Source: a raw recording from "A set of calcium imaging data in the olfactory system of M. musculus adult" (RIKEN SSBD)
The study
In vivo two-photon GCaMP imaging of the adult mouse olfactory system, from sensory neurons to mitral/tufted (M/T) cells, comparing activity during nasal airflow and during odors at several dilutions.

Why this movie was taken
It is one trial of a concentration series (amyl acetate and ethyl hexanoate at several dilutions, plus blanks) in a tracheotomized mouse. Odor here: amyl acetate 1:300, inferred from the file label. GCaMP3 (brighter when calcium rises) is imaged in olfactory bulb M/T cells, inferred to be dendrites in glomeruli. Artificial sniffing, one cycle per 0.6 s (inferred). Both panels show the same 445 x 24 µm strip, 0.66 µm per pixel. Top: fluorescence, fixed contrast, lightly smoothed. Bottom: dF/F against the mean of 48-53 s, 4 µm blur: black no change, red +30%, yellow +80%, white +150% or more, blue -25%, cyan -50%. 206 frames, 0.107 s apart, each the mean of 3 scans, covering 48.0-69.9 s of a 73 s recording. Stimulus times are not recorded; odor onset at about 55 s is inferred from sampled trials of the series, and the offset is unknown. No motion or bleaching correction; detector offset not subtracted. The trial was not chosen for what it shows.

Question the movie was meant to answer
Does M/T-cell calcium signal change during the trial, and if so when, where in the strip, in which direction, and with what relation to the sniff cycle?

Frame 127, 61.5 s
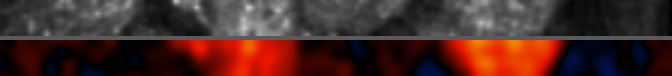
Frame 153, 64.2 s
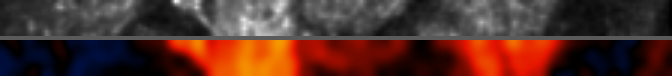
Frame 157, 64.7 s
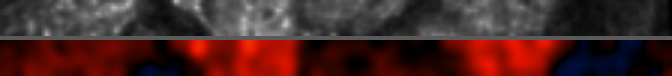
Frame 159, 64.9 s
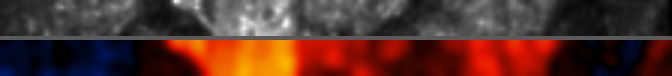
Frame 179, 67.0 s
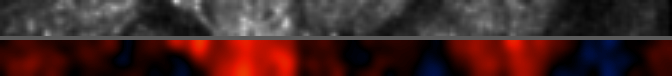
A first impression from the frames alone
A strongly odor-driven glomerulus becomes more active after the inferred odor offset, with airflow-timed bursts about twice their pre-odor size. Seen: the M/T tufts decline through the odor period (about +125% at 56.2 s, crests near +40% by 61.2 s). After about 61.9 s their crests climb back to +53-58% and barely fall by 69.8 s, at the pre-odor cycle timing. Adaptation followed by washout should give a continued fall. Inference: sensory terminals released from presynaptic inhibition, receptor neurons sensitized to airflow, or M/T tufts left depolarized by the odor. Lingering ester is an alternative, but the second responder stops bursting over the same sniffs.

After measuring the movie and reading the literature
Airflow-timed bursts double after an odor ends
In one spot of one mouse's smell centre, the small calcium pulses that follow each puff of nasal air were about twice as large after an odor was judged to have stopped as before it, in all four odor trials examined and not in the one no-odor trial; whether leftover odor in the nose causes this is untested.

The cause is untested: there is no record of odor at the nose, of valve or pump, or of sensory input, and the blank trial never excited this glomerulus, so it cannot exclude leftover odor.

What is seen is firm but narrow. One glomerulus in one mouse pulses with each artificial sniff in clean air. Odor drives its mitral/tufted tufts hard and they adapt. After the inferred offset, each puff gives a larger pulse than before odor, until the excerpt ends 8 s later. This holds in 4 of 4 odor trials (amyl acetate at three dilutions and ethyl hexanoate, x1.6-2.2) and 0 of 1 blank (x0.84). In this movie the swing goes from 16.6% to 31.3%, and the attached soma follows. Relative to mean brightness the growth is only x1.4. Motion is negligible, and a detrended fit agrees, so averaging, the excerpt or the display did not create it.

"More active" needs narrowing. The mean does not rise here (39% late odor, 38% after), and crests clearly exceed late-odor crests in 2 of 4 trials. The growth of the swing is not explained by mean level alone: at matched means, post-odor swings are about twice late-odor swings in 3 of 3 trials where sniffs could be matched.

Two readings remain close. An after-effect on the airflow response (about 45%) is favoured because the other amyl acetate responder loses its sniff modulation within two sniffs in 2 of 3 trials, and because the pulses drift from odor phase toward clean-air phase in 3 of 3. Residual odorant (about 40%) is favoured by a raised mean, by a tail in the other responder that follows dilution (+23, +18, +1%), by faster fading of the pulses in the two dilute trials, and by slow loss of modulation with a rising mean in the other responder at 1:100. Odorant held in mucus and sensitizing receptor neurons to airflow would be both. Release from inhibition and lasting depolarization are guesses here.

It is not a rule. Of 8 strongly excited glomerulus-trial pairs, only this glomerulus's 4 show clear doubling; after ethyl hexanoate, the left glomerulus loses its airflow pulses (x0.27). The neighbour G3 gains modestly in 4 of 4 odor trials, so part may be a general rebound.

The record has no text on this, and the probable source paper could not be read. The nearest paper opened (PMC8059884) reports glutamate drive outlasting odor; the remainder is that airflow-locked swings grow after offset. Odor afterimage work, probably closer, could not be opened. Odor-sensor traces with sensory-terminal imaging would decide.

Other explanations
1. Residual odorant in nose or mucus driving G2, which responds strongly in 4 of 4 odor trials (about 40%). FOR: the dilution-ordered G4 tail and G2 fade, raised mean, phase starting near the odor phase. AGAINST: loss of G4 modulation in Aa300/Aa900, phase drifting toward the airflow value with the swing still large. In Ehx the swing starts at 12 (61.4 s) and grows to 28 by 64 s, which fits neither steady washout nor simple release unless recovery from desensitization is added. It merges with the best reading if retained odorant sensitizes the airflow response.
2. Field-wide rebound or changed flow (about 10% as main cause). FOR: G3 rises in 4 of 4 odor trials, including columns far from G2, so it is not just light from G2. AGAINST: G2 rises most, G5 does not rise consistently, blank flat.
3. Indicator nonlinearity: GCaMP gives larger swings on a raised calcium level (established knowledge). It may supply part of the pre-to-post ratio; the matched-mean comparison argues against it as the only cause, though odor adaptation could itself shrink late-odor swings (about 3% alone).
4. Motion, scaling, averaging (about 2%): see tried_and_rejected.

Among 8 strongly odor-excited glomerulus-trial pairs (G2 x4, G4 in three Aa, G1 in Ehx2700), airflow bursts clearly doubled only in G2's 4. So this is a property seen in one glomerulus, not a rule for strongly driven ones.

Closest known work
Nearest OPENED paper: PMC8059884. Glutamate drive onto M/T cells in single glomeruli includes prolonged increases that return slowly to baseline after odor offset, and adapting or facilitating inhalation-linked responses. Same: glomerulus-specific activity outlasting odor. Left as new: inhalation-locked swings larger after offset than both before and late in the odor; not described in the passages read.

Other opened papers, passages only:
- PMC6397952: a subset of M/T cells responds to concentration decrements within a sniff; differs, a step response, not a gain change lasting 8 s.
- PMC3027679: airflow alone paces rat M/T cells; no after-odor enhancement seen.
- PMC7378796: sniff-locking of receptor and projection neurons; no odor-history effect seen.
- PMC4585128 (no passage matched, abstract only): habituation after 30 s odor with reduced responses, the opposite direction and tested with odor.
- PMC4672005: adaptation and intensity; no matching result seen.

Not opened, leads only: PMC3761593, Patterson et al. 2013, "odor afterimage" (not in collection), probably the closest in kind; Matsumoto et al. 2009, persistent mitral discharge (citation); PMC4299258, odorant receptors and mechanosensitivity (not in collection). The after-effect could already be described in these.

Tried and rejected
- Processing: the movie averages 3 scans per frame (0.107 s, about 5.6 frames per sniff), lightly smooths, and covers 48-69.9 of 73 s in a narrow strip at one depth. Averaging and sparse sampling reduce swings equally before and after; a detrended fit that does not use maxima and minima gives the same growth. The dF/F base cancels in the within-ROI ratio. The excerpt hides how long the effect lasts. Unsubtracted detector offset affects percentages, not the swing ratio, but does affect the fractional x1.4. There is no z control, but a focus change would not be confined to one glomerulus with a sharp border.
- Lateral motion 0.1 source pixel or less in the four odor trials shown; the blank's motion lines were cut from the output. The first motion script failed.
- The blank is an imperfect control: its right territory rises about 12% and G1 falls about 9% during 55-61 s, so its valve carries solvent, trace odor or a flow change, and it never excited G2. Its G2 pre-odor swing (9.7) is lower than in Aa trials. So "no growth in the blank" does not separate an after-effect from residual odor.
- Return of the pre-odor swing (17.1, 16.6, 14.7 in trials 12, 13, 14) suggests recovery between trials; order is inferred from file numbers.
- Corrected from my first draft: the right-hand response is a clear offset marker in 2 trials, not 4; phase recovery in Aa is incomplete relative to G3, which itself shifts 10-20 deg.

